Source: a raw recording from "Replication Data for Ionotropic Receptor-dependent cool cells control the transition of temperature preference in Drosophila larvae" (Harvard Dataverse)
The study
The authors ask whether temperature-sensing neurons in the larval head, the dorsal organ cool cells (DOCCs; three per side, each with a dendrite bulb), contribute to a change in temperature preference during larval life. They use behaviour, optogenetics, immunostaining and calcium imaging.

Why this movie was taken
It is one of 21 recordings made to measure DOCC calcium at 72 and 120 h after egg laying. This is the head of a live 120 h (late third-instar) larva held in PBS between slide and coverslip. Ir21a-Gal4;UAS-GCaMP6m labels DOCCs; not all need be in view. Grey is GCaMP6m fluorescence (brighter = more calcium) plus background, probably autofluorescence. Each frame is a maximum projection of a confocal z-stack; 88 frames, 2.40 s apart, 0 to 208.7 s; 0.298 µm/pixel. Nominal protocol: about 26 °C for 30 s, then cooling towards 14 °C at 30-60, 90-120 and 150-180 s (about frames 13-26, 38-51, 63-76), each followed by 30 s rewarming. Actual temperature is unknown and may be offset by several seconds. Contrast is fixed for this movie only. There is no motion correction, so movement or focus shifts can also change brightness.

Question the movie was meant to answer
Does DOCC fluorescence change during the temperature cycles at this age, and if so when and by how much?

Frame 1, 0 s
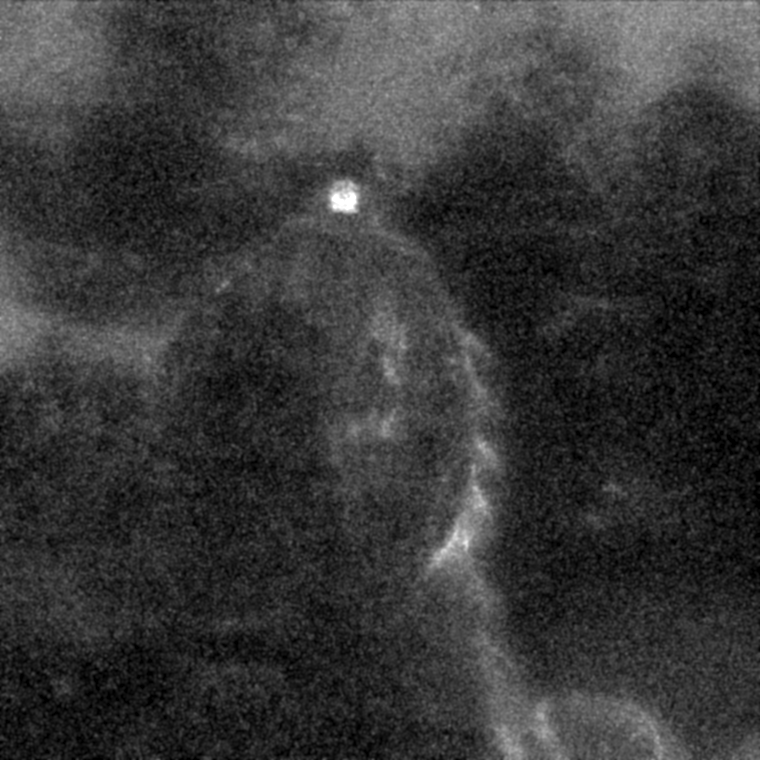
The larva's dorsal organ cool cells (DOCCs) are sensory neurons that send dendrites ending in bulbs toward the head surface and axons toward the brain. Other work shows that they depend on the ionotropic receptors Ir21a, Ir25a and Ir93a. Cooling depolarises them and raises their calcium, while warming lowers it, so they report temperature change as well as temperature itself. GCaMP6m turns that calcium into fluorescence, and three cooling and rewarming cycles will test whether the response is present in this late third-instar animal, when temperature preference is shifting.

At the nominal warm baseline, one compact structure about 6 µm across stands far above everything else, at the apex of an arched tissue outline. It is probably a surface sensillum such as the dorsal organ's dome, with autofluorescent cuticle, rather than DOCC bulbs: those bulbs form inside the larva (PMC4851551), and in other larvae of this series they lie about 50 µm behind the apex. The faint patches inside the arch are where DOCC cell bodies and dendrites should be, although they, like the brighter strands along its flank, could equally be autofluorescent tissue.

Brightness alone does not show that cells are active, since GCaMP abundance also contributes, and the compact structure's core is clipped at this contrast. A repeated change in the inner structures, locked to the cycles, would be the telling evidence.

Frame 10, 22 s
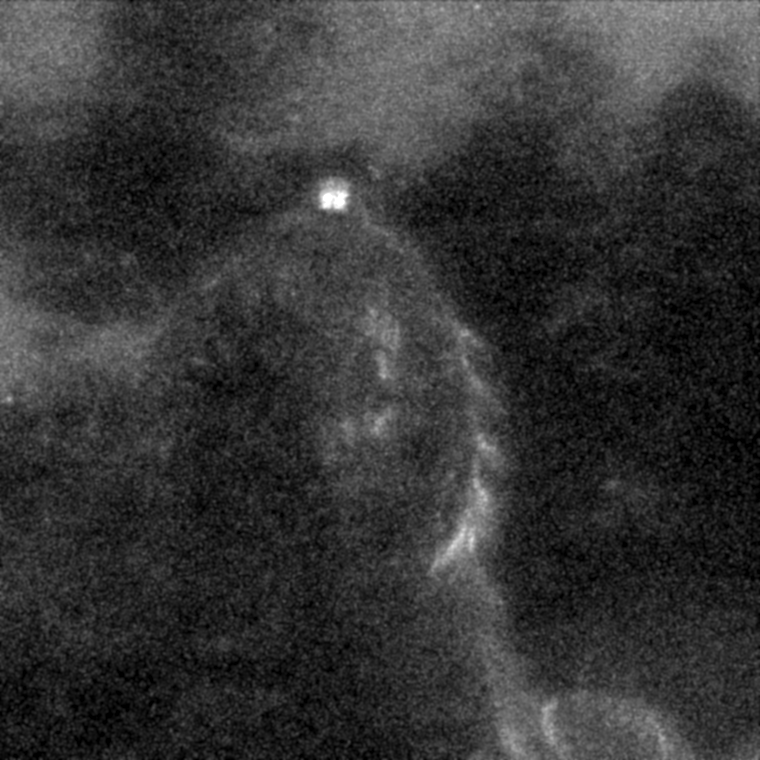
The cool cells show no clear calcium change during this warm baseline, as expected if the temperature is steady. The faint patches inside the arch, the likely place for DOCC cell bodies, keep the same brightness, and no dendrite can be traced. The compact structure at the apex also holds to within several per cent, but its clipped core makes it a poor gauge.

What does change is the living head, which deforms slightly. Between about 19 and 22 s the compact structure shifts sideways by 4-5 µm and the inner patches by about 2-3 µm the same way, while the flank strands hardly move. Weak contraction of the head or mouthpart muscles is a likely cause, but slow settling under the coverslip is possible.

After the shift, the compact structure's core separates into two bright lobes beneath a dimmer cap. Structure this fine, right at the surface, fits parts of a cuticular sensillum at least as well as packed dendrite bulbs. The new view probably reflects tilt or focus, not calcium.

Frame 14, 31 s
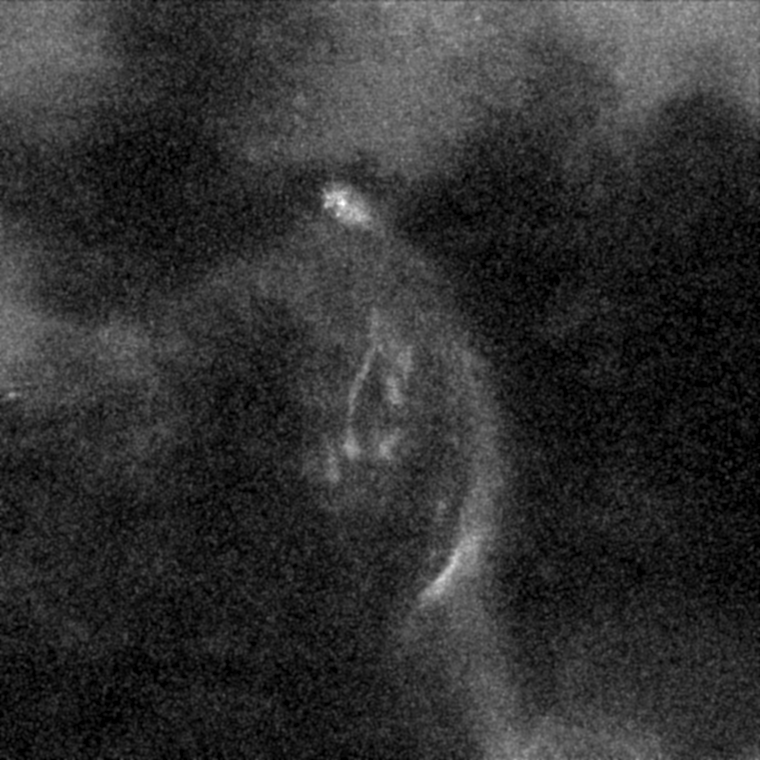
At least one cool cell probably begins its calcium response here, at the onset of nominal cooling. Inside the head a thin process, no more than a hint at 24-26 s, is clear by 29 s and brighter at 31 s, and the deep patch it leads to gains about 40-50% over its baseline by 29 s. A patch beside it does not brighten. In other larvae of this series a DOCC cell body and its dendrite light up in the same way at about this time, so the deep patch is probably a cell body and the process its dendrite. A change of depth could still contribute.

The depth of view does change. By 29 s the whole field, including areas outside the animal, has darkened and the compact apical structure has lost about 17% of its signal, before any large movement. That is a focus shift with temperature, not falling calcium.

Between 29 and 31 s the head then makes an abrupt movement of several micrometres, probably muscular. The jagged flank folds smooth into one curve, which favours cuticle over neurites, and the compact structure smears into a speckled oval. Whether cooling triggered the movement cannot be told.

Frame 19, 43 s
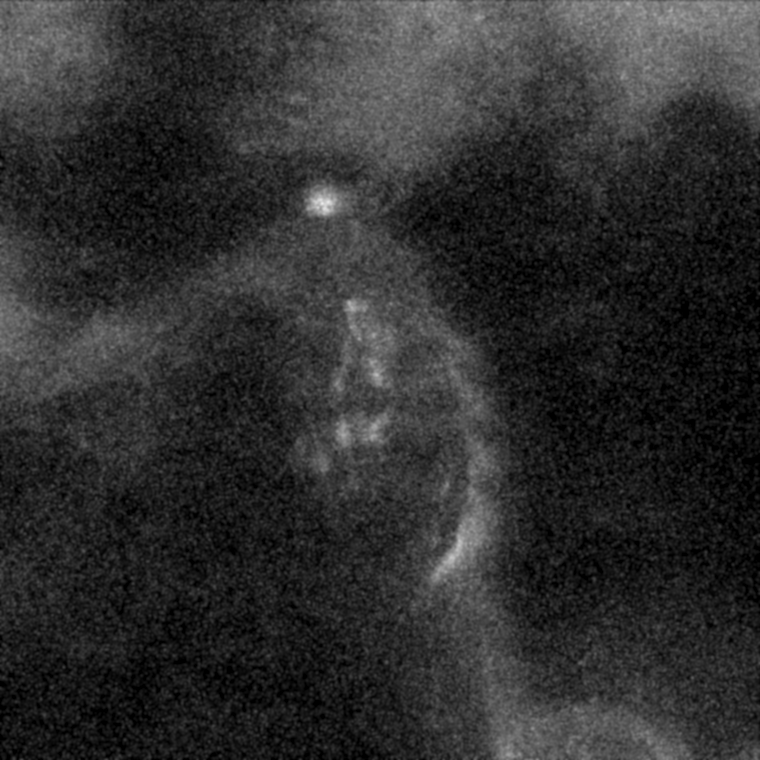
The cool cell keeps up its probable calcium response through the first 13 s of nominal cooling. The thin process stays at its brightest until about 38 s, and the deep patch at its base holds nearly one and a half times its baseline, while the patch next to it stays much the same. From 34 s a small knob appears at the end nearest the apex. A cell body, a process about 40 µm long and a terminal knob reproduce the form of a DOCC with its dendrite bulb, as seen in other larvae of this series.

Between 41 and 43 s the head tip moves about 6 µm and the inner structures about 4 µm. The deeper part of the process fades while the knob and cell body stay bright, so a change of tilt explains this better than falling calcium.

The compact apical structure returns from a smeared oval to a round spot by 34 s but stays about a third dimmer than at baseline, with almost no clipping left to hide a rise. Its signal moves opposite to a cooling response, in step with the darker field, so it follows focus or tilt rather than DOCC calcium.

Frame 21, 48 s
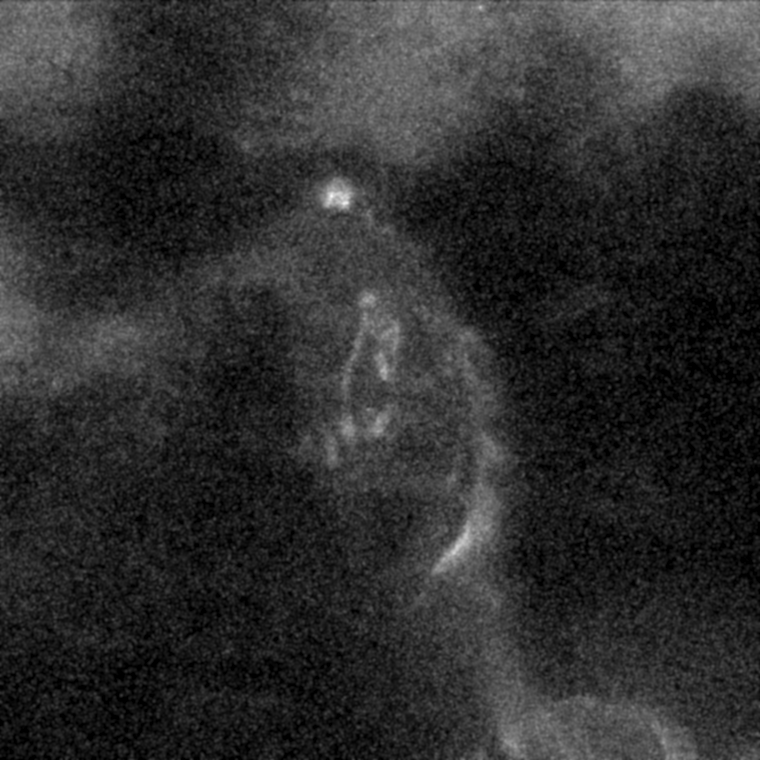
The cool cell's probable calcium response persists about 18 s into nominal cooling. The cell body at the base of the thin process remains some 30-40% above its warm baseline, the process is continuous again by 46 s, and the knob, the likely dendrite bulb, is still much brighter than before cooling. The short segment lying beside the process varies much less, so it is probably background tissue or a cell that does not respond. The process had faded at 43 s while the head was displaced and is recovered as the head returns, which supports tilt as the cause of that brief loss.

The head tip moves back about 4 µm by 48 s, and the inner structures more than half as far, probably under local muscle pull.

The compact apical structure stays about a third below its warm level and its core is not clipped, so saturation is not hiding a rise there. It again shows two bright lobes under a dimmer cap, as at 22 s. That recurrence supports real subunits, probably of a surface sensillum, seen at a favourable tilt.

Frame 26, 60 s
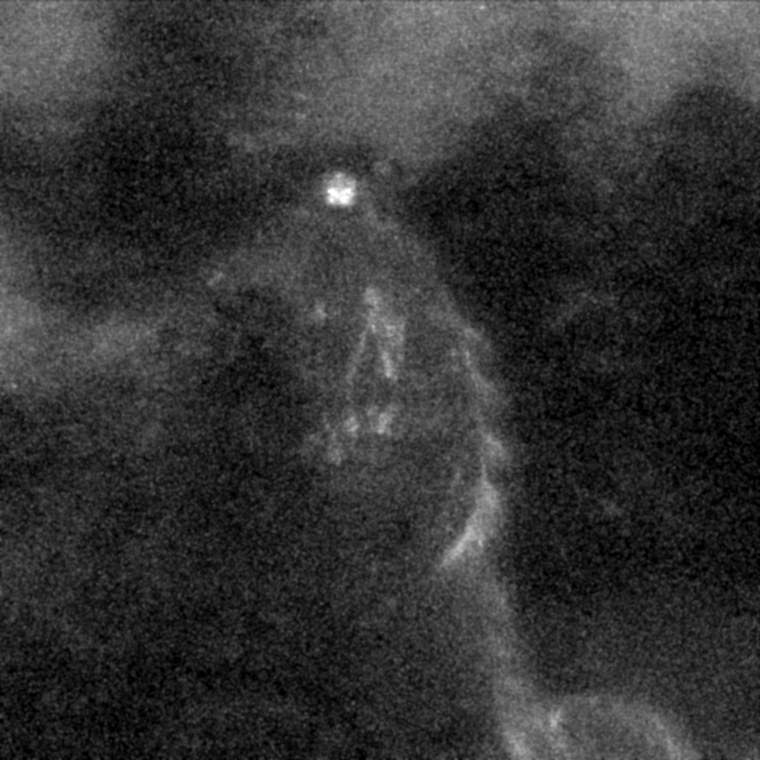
The cool cell is still in its raised state at the end of nominal cooling. Its cell body stays about 30% above the warm baseline from 50 to 60 s and the dendrite-like process remains traceable, somewhat weaker than at its brightest. That is what a sustained cooling response with partial adaptation would look like, though slow drift in depth could also weaken the process. The knob and the neighbouring strand appear to converge, as bundled neurites or overlapping tissue would.

The compact apical structure does the opposite of a cooling response. It stays about a third below its warm level to 55 s, edges up by 58 s, and by 60 s has jumped to about 90%. The whole field brightens in the same frames, including areas outside the animal, the flank line sharpens and a small spot appears inside the arch, while the deep cell bodies do not jump. The rise is therefore a return of the warm focus, just as rewarming nominally begins, and not a late calcium rise.

The sharper core resolves into several bright points under the dimmer cap. These are probably parts of a surface sensillum, so they do not count DOCC bulbs.

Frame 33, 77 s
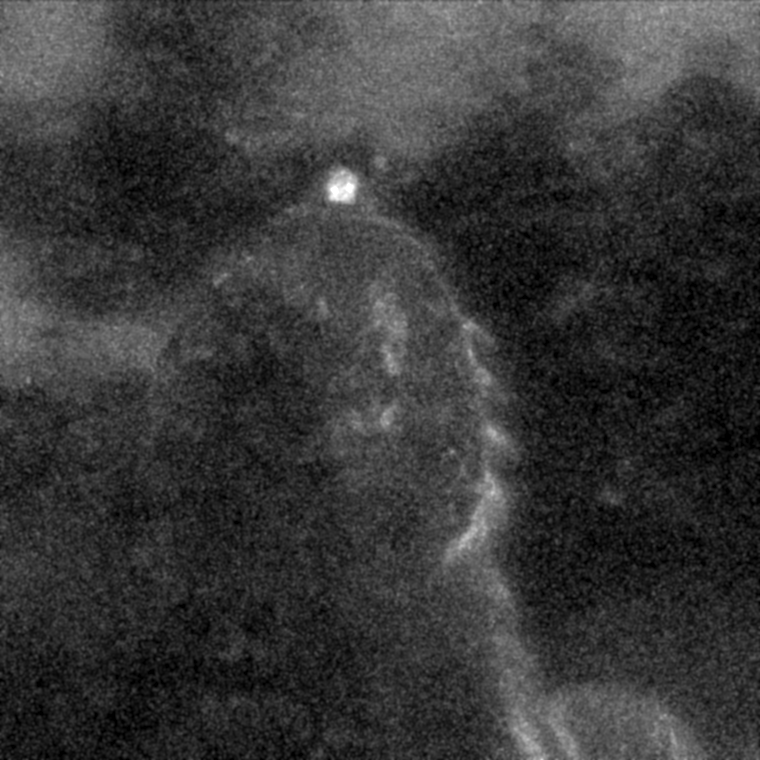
The cool cell's calcium now falls as rewarming takes hold. The thin process weakens steadily from 62 s and is lost by 77 s, its knob dims, and the cell body at its base drops from about 30% above the starting level to slightly below it. A second, fainter deep spot farther back dims too. The neighbouring deep patch and the short segment hold their brightness, so the loss is confined to the structures that had brightened in cooling.

A change of view does not explain this well. From about 65 to 77 s the head tip moves roughly 1 µm, the field brightness is nearly constant and the compact apical structure stays within a few per cent, yet the process disappears. The delay of about 12 s into nominal rewarming for half the cell body's fall matches that of DOCCs in other larvae of this series and probably reflects thermal lag plus slow calcium clearance and GCaMP decay.

The arch's edge becomes a continuous line and the small spot beside the upper patch clears early in this period, as the warm focus settles. The compact structure is back at its baseline level, two-lobed and partly clipped, and reports that focus rather than calcium.

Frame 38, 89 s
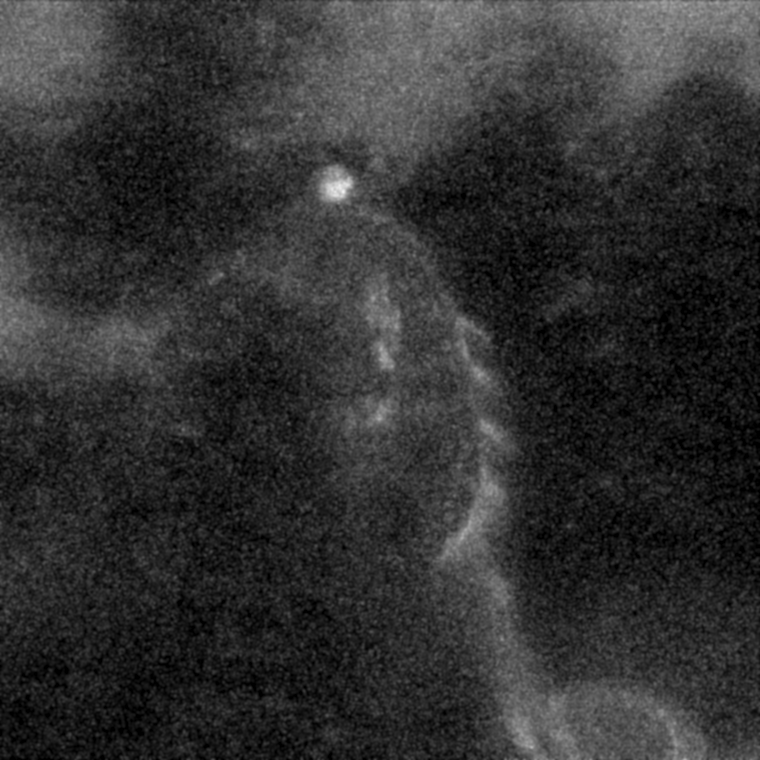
The cool cell completes its calcium fall. By 86-89 s the cell body at the base of the former process is about a quarter to a third below its starting level, and the process cannot be traced, while the neighbouring deep patch and short segment keep their brightness. A fall below the starting level is expected, since warming actively suppresses DOCCs, although drift in depth may contribute.

The compact apical structure tells a different story. It stays at its warm level through 84 s, then loses a quarter of its signal by 86 s, and the whole field, including areas outside the animal, darkens between 84 and 89 s. This is the same focus shift that came with the first cooling, arriving a few seconds before the second nominal cooling. It comes after the neuron has already dimmed, so the two changes have different causes and this dimming is not the calcium fall of rewarming.

At 82 s the structure briefly doubles sideways and is single again by 84 s, so the head tip probably twitched by a few micrometres during the z-stack; a second bulb lighting up is unlikely.

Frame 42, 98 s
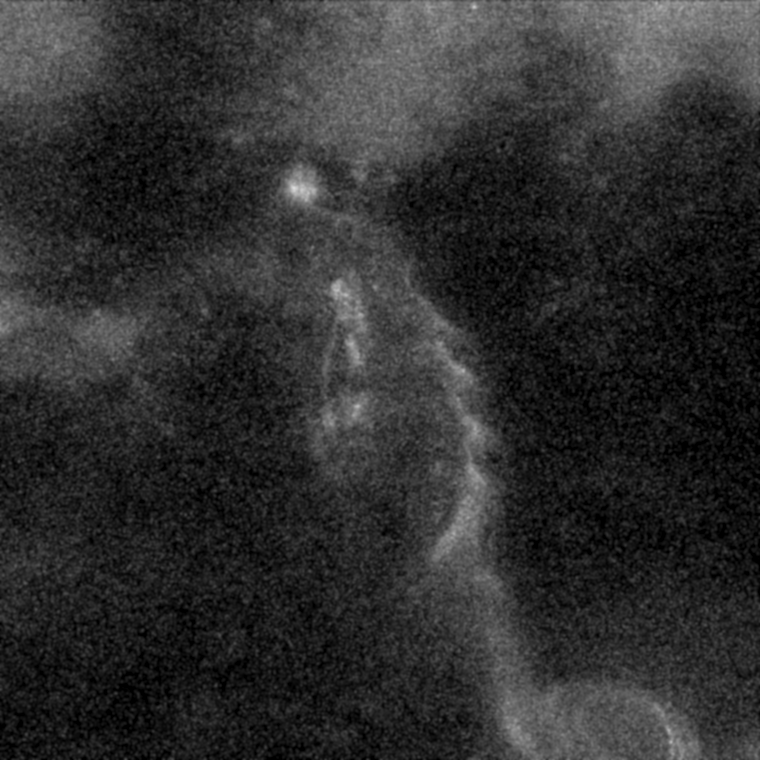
The cool cell mounts a second calcium response. The cell body at the deep end of the thin process starts to brighten at 91 s, is clear by 94 s and by 96 s is about 1.8 times its level at 86-89 s; the process itself appears at 96 s. Neighbouring patches change little, the head tip moves only 1-2 µm, and the compact apical structure and the field have already settled at their darker, cooled level. The darkening came several seconds before the neuron brightened, which argues against focus as the cause. Timing about 4-6 s into nominal cooling and a repeat of the first cooling make DOCC calcium the best reading.

Between 96 and 98 s the head tip then swings about 11 µm sideways. The inner structures travel about 9 µm and the rear flank less than half as far, so the head bends, probably by muscle contraction. The compact structure dims and spreads in that frame, which tilt or defocus explains. The knob, the likely dendrite bulb, jumps in brightness at the same moment, so the bend may have brought it into better view on top of any calcium rise.

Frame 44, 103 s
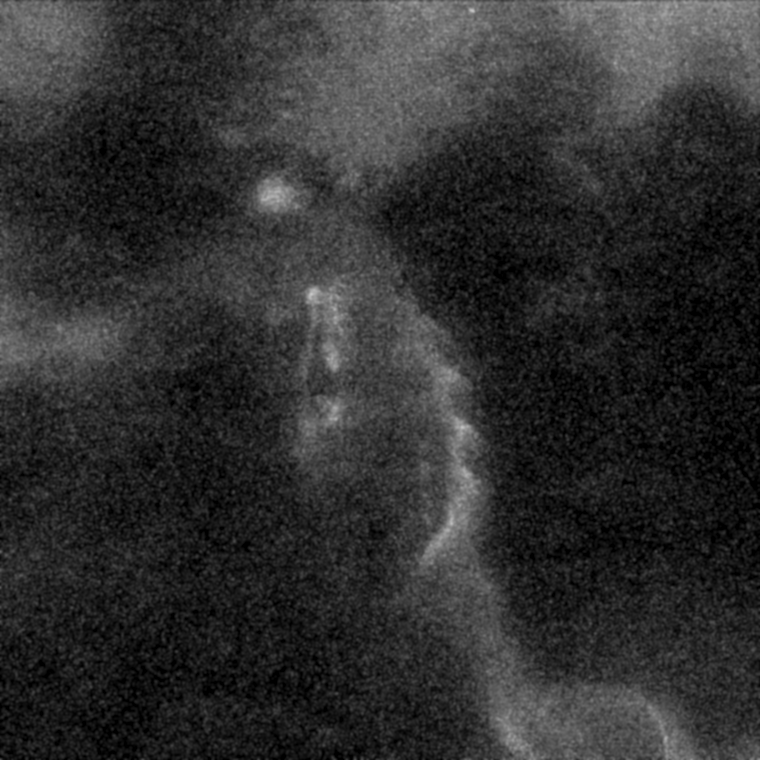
The cool cell probably keeps up its calcium response about 13 s into the second nominal cooling, while the head goes on bending. The thin process remains at about twice its quiet contrast, and the knob, the likely dendrite bulb, stays more than twice as bright as it was before 98 s. The cell body softens by 103 s, but the view is blurring then, so this is not good evidence of falling calcium.

The head tip moves about 8 µm further in the same direction, 3 µm by 101 s and the rest by 103 s. The inner structures nearly keep pace, at 6-7 µm, and the rear flank moves about half as far. This is probably sustained muscle contraction, since drift of the whole animal would carry all parts equally.

The compact apical structure dims further, becoming broader and stretched sideways as the arch's edge beside it fades. Tilt, defocus or motion during the z-stack explains this, because calcium would not blur the outline. Its core is not clipped, so no rise is hidden there. The size of the neuron's response cannot be read safely during such movement.

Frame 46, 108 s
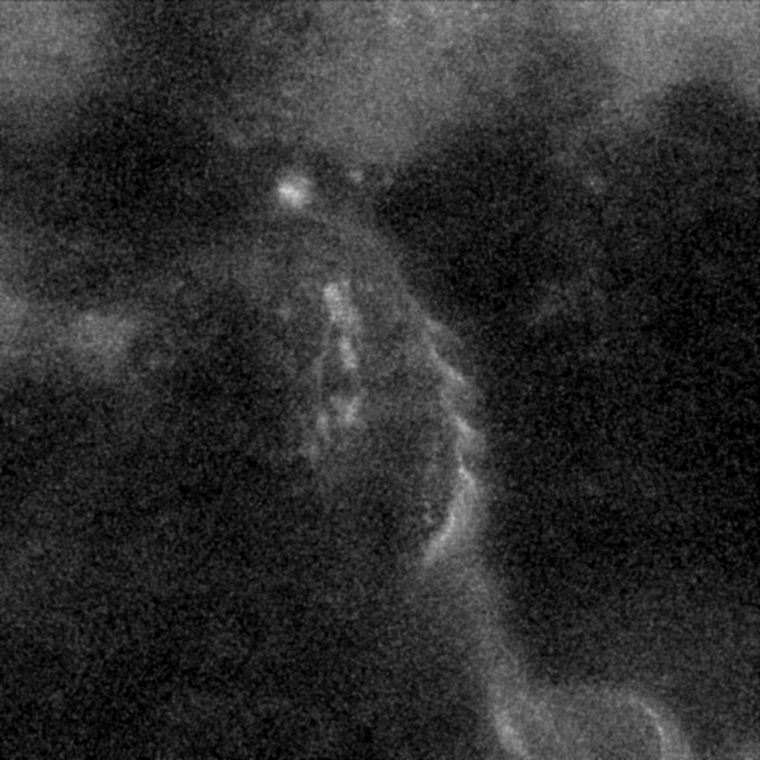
The cool cell is still in its raised state about 18 s into the second nominal cooling, seen through a moving head. At 106 s the whole view blurs: the thin process is nearly lost to the eye and its cell body merges into a diffuse patch. By 108 s the process is traceable again and the cell body is back at about 1.6 times its level before this cooling. A loss and return within one frame is movement, not calcium, but the level it returns to is the same raised one, so the response outlasts the disturbance. The knob stays bright throughout.

The head tip stays almost in place until 106 s, then shifts 5-6 µm back toward the flank by 108 s. The inner structures move about 4 µm with it and the flank less, as if the head muscles were relaxing.

The compact apical structure is broad and stretched at 106 s, then rounder with a brighter core by 108 s, as the arch's edge clears. It remains well below its warm level, so recovery from tilt or motion blur is the simpler reading.

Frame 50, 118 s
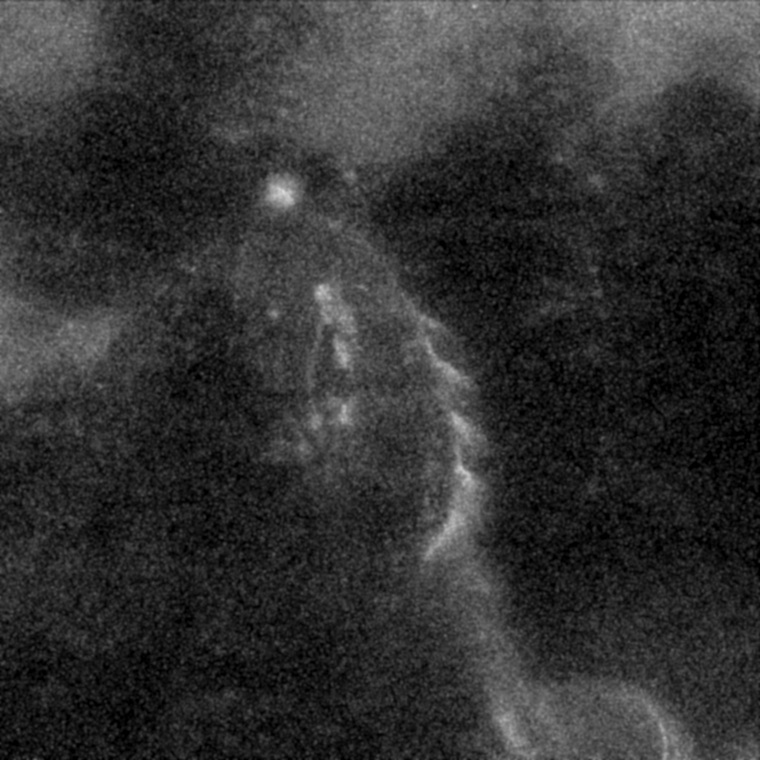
The cool cell sustains its calcium response to the end of the second nominal cooling. From 110 to 118 s the cell body stays at roughly 1.6 times its pre-cooling level, the thin process stays traceable at two to three times its quiet contrast, and its knob remains bright. A fainter spot deeper in the head is raised too, perhaps a second DOCC cell body. The short segment and the neighbouring deep patch rise less in proportion. This repeats the first cooling, although the focus is also different in the cold, so the true size is uncertain.

The head tip is still active: it moves about 3 µm toward the flank by 113 s, then about 7 µm back by 115 s, carrying the inner structures with it while the flank barely moves. The neuron's raised level survives both moves, which is hard to explain by tilt alone.

The compact apical structure recovers only slightly, staying about a third below its warm level with an unclipped core. By 118 s the whole field starts to brighten and a small spot sharpens inside the arch, as also happened near 60 s. That is the warm focus returning, not a calcium rise.

